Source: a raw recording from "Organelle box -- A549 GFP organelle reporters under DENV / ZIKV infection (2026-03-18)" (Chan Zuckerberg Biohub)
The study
Live A549 human lung adenocarcinoma cells, each well carrying one GFP-tagged organelle marker, were imaged in 3D every 6 h on a spinning-disk confocal, in two uninfected wells and in wells given Dengue or Zika virus. The collection allows organelles and cell shape to be compared between conditions.

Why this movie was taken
It is one field of an uninfected control, well A2, one of 16 uninfected fields with this marker; it was not chosen for what it shows. Left: GFP-tagged TOMM70, a marker for the mitochondrial outer membrane, as a maximum projection that may not span the cells' whole depth (gamma 0.7, fixed contrast; the brightest parts can saturate). Right: label-free phase of the same field, one plane, reconstructed from brightfield. Scale 0.353 µm per pixel. There are only 4 frames, at 0, 6, 12 and 18 h after the first; in the infected wells filming began a few hours after virus was added. Cells can move, divide or detach unseen between frames. Bleaching, drift and focus were not corrected. Fields of one well may overlap and are not independent replicates.

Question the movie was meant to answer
Without virus, what do the mitochondria, the cells and their coverage of the field look like over 18 h, and does anything change, as a baseline for the infected wells?

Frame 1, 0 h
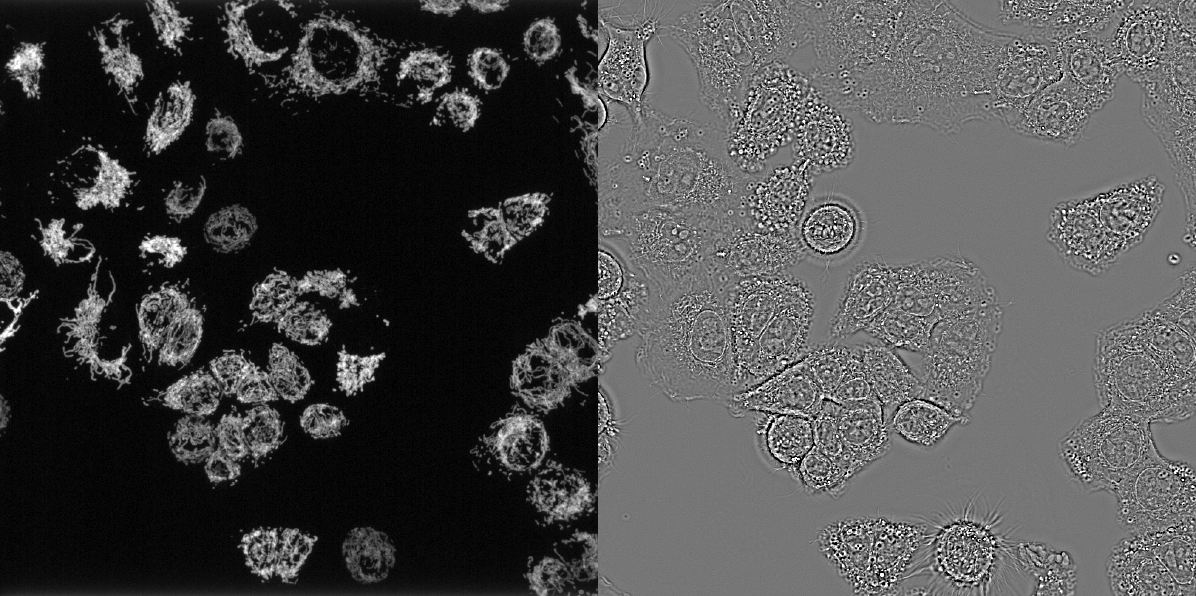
These A549 cells are an epithelial cancer line that spreads on the substrate, adheres in islands and divides about once a day in good culture. TOMM70 sits in the mitochondrial outer membrane, where it receives chaperone-bound precursor proteins for import, so the GFP tag outlines the mitochondria but does not report their membrane potential or respiration. Fusion, fission and transport along microtubules continually reshape this network. In other work, Dengue virus has been reported both to impair mitochondrial fusion [PMC4696832] and to elongate the network [cited in PMC7920353], and Zika to fragment it [PMC7785723]; this well shows how much shape varies without virus.

At the start the culture is sub-confluent: cohesive islands with thin, spread margins cover roughly two-thirds of the field, leaving open substrate to grow into. Most mitochondria are tubular and gather around dark nuclei, but neighbouring cells differ widely. One extends long, loose tubules, others pack theirs into dense clumps beside the nucleus, and some scatter short pieces toward the edge. A few cells are heavily granular in phase, perhaps with lipid droplets or other vesicles.

Two rounded cells, one at the edge of a granular group and one lower down still anchored by radiating retraction fibres, have mitochondria spread through a round body, with tagged TOMM70 little more than half as bright as is typical here. Both are probably in mitosis, as may be a round cell cut by the left margin, though without a chromatin marker early detachment remains possible. Dimness does not identify mitosis, since two flat granular neighbours of the upper cell are rather dim too.

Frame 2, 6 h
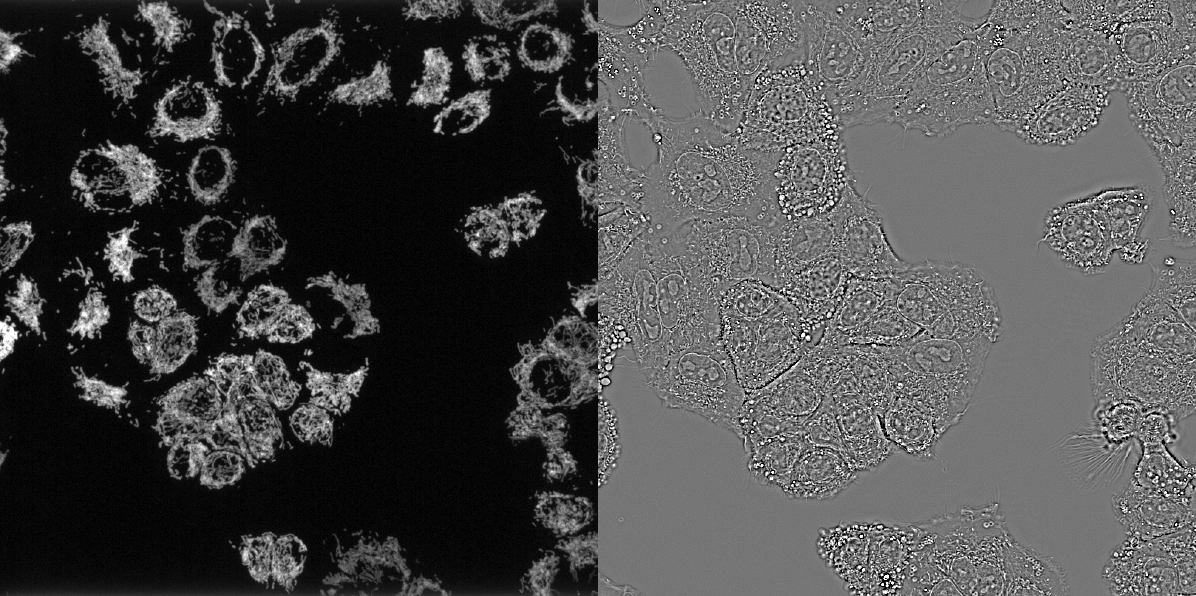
Both rounded cells have probably completed mitosis and re-spread, which supports the mitotic reading over early detachment. Where the upper one stood, fairly dim-TOMM70 cells now lie flat, with mitochondria ringing their nuclei; dim cells here, counting the granular neighbours, number four where there were three, as one division would give. They are somewhat brighter than the rounded cell was, and those neighbours were already dim, so brightness alone cannot prove descent. The lower cell has given way to a thin, spread patch with more than one nucleus and mitochondria as dim as before, which fits inherited weak marker expression. Division itself fell between frames.

At the right margin, two small rounded cells sit side by side beside retraction fibres, probably sisters late in or just after cytokinesis, so proliferation continues. In a granular group beside the large island, two mitochondrial networks now read as three, suggesting another division.

Flattening and spreading have closed the gaps inside the large island and the cleft between it and the cells above, and cells now cover nearly 70% of the field. Wide substrate remains open and the isolated pair is still separate. Mitochondria stay mostly tubular and perinuclear. The longest, loosest tubules are no longer evident, but without a matching shift in neighbouring cells this looks like individual remodelling or movement rather than a culture-wide response. Some cells remain heavily granular.

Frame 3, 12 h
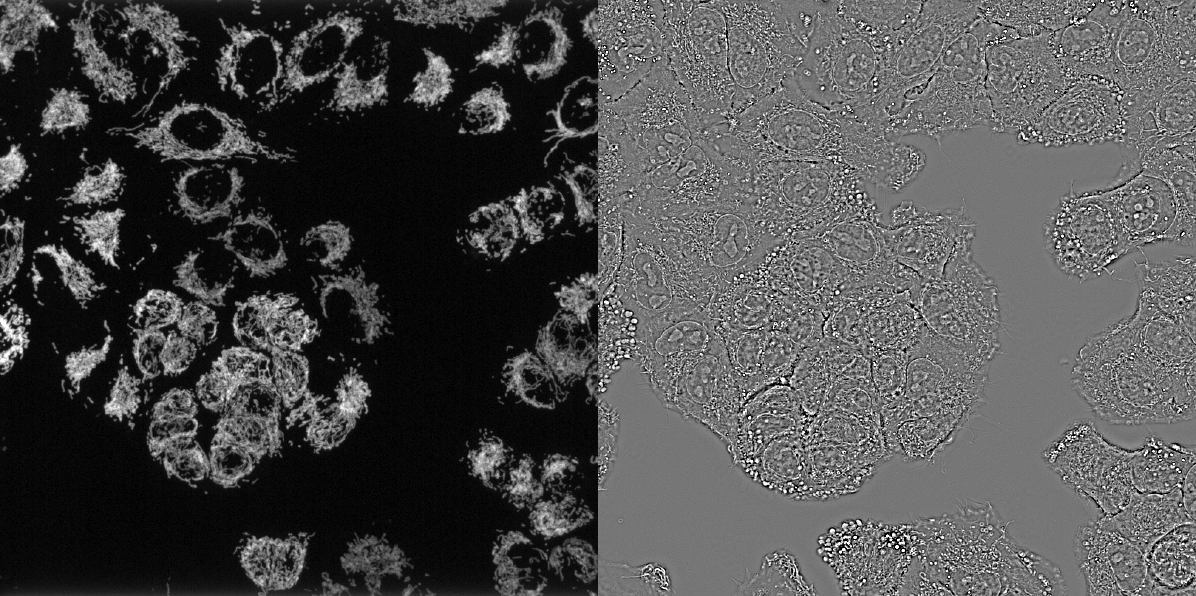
The uninfected culture keeps dividing and spreading, now over nearly four-fifths of the field, and its mitochondrial networks change shape along with the cells. The presumed sisters at the right margin are gone as rounded bodies and flat cells occupy that area, consistent with re-spreading after cytokinesis, although a slit of bare substrate now separates them from the cells above, so contacts break as well as form. Below them a large cell has rounded up at the field edge, with mitochondria around a clearer middle, and is probably entering or in mitosis. The isolated pair now touches cells at the right margin, the two bare gaps at the far upper left have closed, and new cell edges reach in from beyond the lower border.

The clearest remodelling is above the large island. A cell that was compact and heavily granular with a mitochondrial ring has probably spread: a cell there now sends long tubules out from both sides of its nucleus, about 60 µm from end to end, most likely along microtubules as the cell flattens. Granules are also sparser in it and the cell below, so granularity can reverse without virus, though a focal shift may contribute.

In the cluster joined to the large island, three networks now read as four smaller ones, suggesting division, although rearrangement is possible. Mitochondria remain tubular, with no culture-wide fragmentation.

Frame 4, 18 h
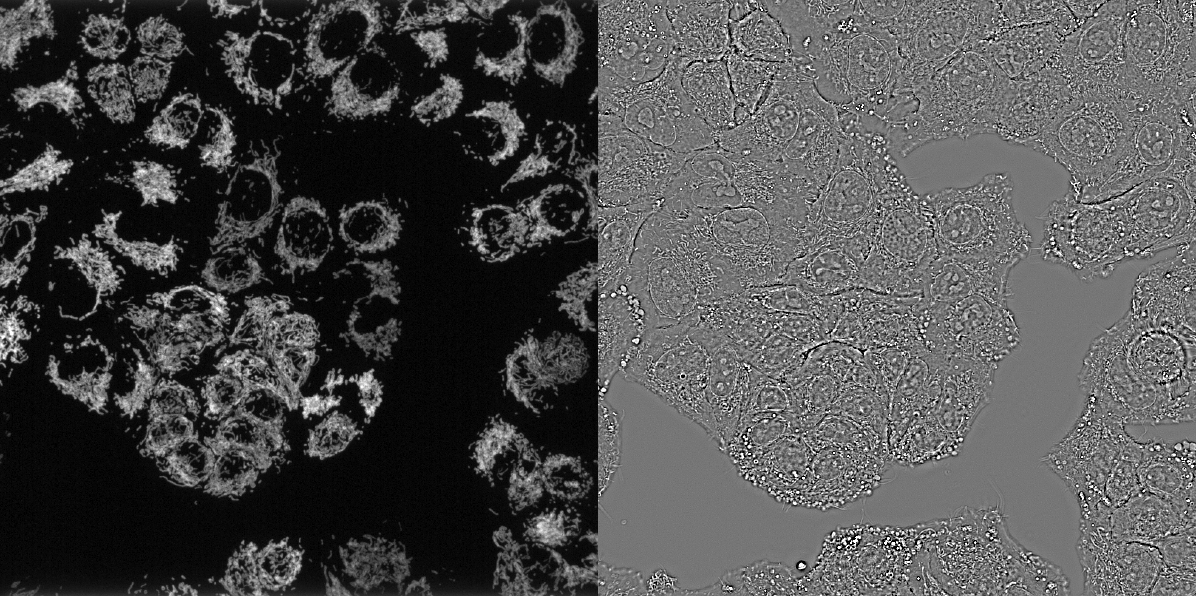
The uninfected sheet keeps expanding, to just over 80% of the field, while its cells rearrange inside it. The large island, already continuous with the upper sheet, has pushed a spread lobe to within a few micrometres of the right-hand pair, with thin protrusions crossing the gap, so a bay of substrate is almost enclosed. Islands along the right margin have met again around the remaining slit, and cells from below the field have joined the lower group. Spreading, migration and proliferation probably all contribute.

At the upper left, two broad, loose networks have given way to four compact ones with strong phase borders, which suggests two recent divisions, though arrival of neighbours cannot be excluded. The long-tubule cell's place is now held by two adjoining compact networks with smaller nuclei, which together carry about as much TOMM70 signal as that one cell did; it has probably divided and shared out its mitochondria, although replacement by neighbours remains possible. The dimmer cell below has meanwhile probably stretched its own tubules.

On the right, a round cell with dim mitochondria throughout its body is probably entering or in mitosis, while the rounded cell at the lower right edge is gone and flat cells lie there, consistent with division and re-spreading. The four-network cluster now overlaps in flatter, less separable arrays, so the suggested division there remains unconfirmed.

Tubules persist through these changes, without culture-wide fragmentation or collapse. Over 18 h, this field's baseline is therefore growing coverage with marked cell-to-cell mitochondrial variation.

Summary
TOMM70 marks the outer membrane of mitochondria, whose shape reflects fusion, fission and transport along microtubules, and also how each cell spreads or rounds. It does not report membrane potential or respiration. At 0 h, cohesive A549 islands surrounded open substrate, and two rounded cells held dim mitochondria throughout their bodies. By 6 h, flat, dim cells occupied both places, so these cells had probably divided and re-spread. A likely sister pair lay at the right margin, and flat cells occupied that area at 12 h, when another cell had rounded at the lower right. Also by 12 h, a compact, granular cell above the large island had probably spread, with long tubules on both sides of its nucleus; at 18 h two compact cells stood in its place, so it had probably divided. By 18 h, two loose networks at the upper left had given way to four compact ones, again suggesting division, and a round, dim cell on the right was probably in or near mitosis. Spreading, migration and probably proliferation extended the sheet throughout, while tubular, mainly perinuclear mitochondria persisted.

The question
The movie answers partly. All four frames show mitochondria that stay largely tubular and gathered around nuclei, with wide variation between cells and no culture-wide fragmentation or collapse. Coverage grows, by phase texture, from about 64% to 69, 78 and 83% of the field: gaps within the large island and its cleft with the upper sheet close by 6 h, the isolated pair touches its neighbours by 12 h, and a lobe nearly reaches that pair by 18 h, although open substrate remains. Contacts also break, since a slit opens along the right margin by 12 h and partly closes by 18 h. No widespread cell loss is evident. Two other uninfected fields, one in each control well, also filled in, but from about 64 to 94% and 41 to 58%, so the baseline depends on local density. Change is therefore normal here, and infected wells need comparison at matched times and densities. Six-hour intervals hide divisions, deaths and cell identities; one field cannot represent the well, and projections limit judgement of connectivity in crowded cells.

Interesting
1. The lower round cell and the flat patch replacing it stay at little more than half the field's typical TOMM70 brightness from 0 to 18 h. Daughters may inherit low tagged-TOMM70 expression, so marker brightness could follow lineage. Confidence is moderate at this site, because ancestry is inferred, and low at the upper one, where neighbours were already dim and the flat cells are brighter than the rounded cell was. Frequent imaging with a nuclear marker, and sorting dim and bright cells for regrowth, would test this.

2. Heavy granularity declines above the large island between 6 and 12 h, as cells there appear to spread, while the lower pair stays granular and the field as a whole shows no such fall. Lipid droplets or other vesicles could be consumed or dispersed. Confidence is low to moderate, since focus or cell replacement could contribute. Lipid-droplet and lysosome dyes with 3D tracking would distinguish these.

3. Networks look long and loose in some spread cells but compact in crowded island cells and probable new daughters, so cell geometry may shape mitochondrial layout independently of virus. Confidence is moderate for the association and low for cause, because flattening also makes tubules easier to resolve. Micropatterned cells of controlled area, measured in 3D with and without microtubule disruption, would test it.

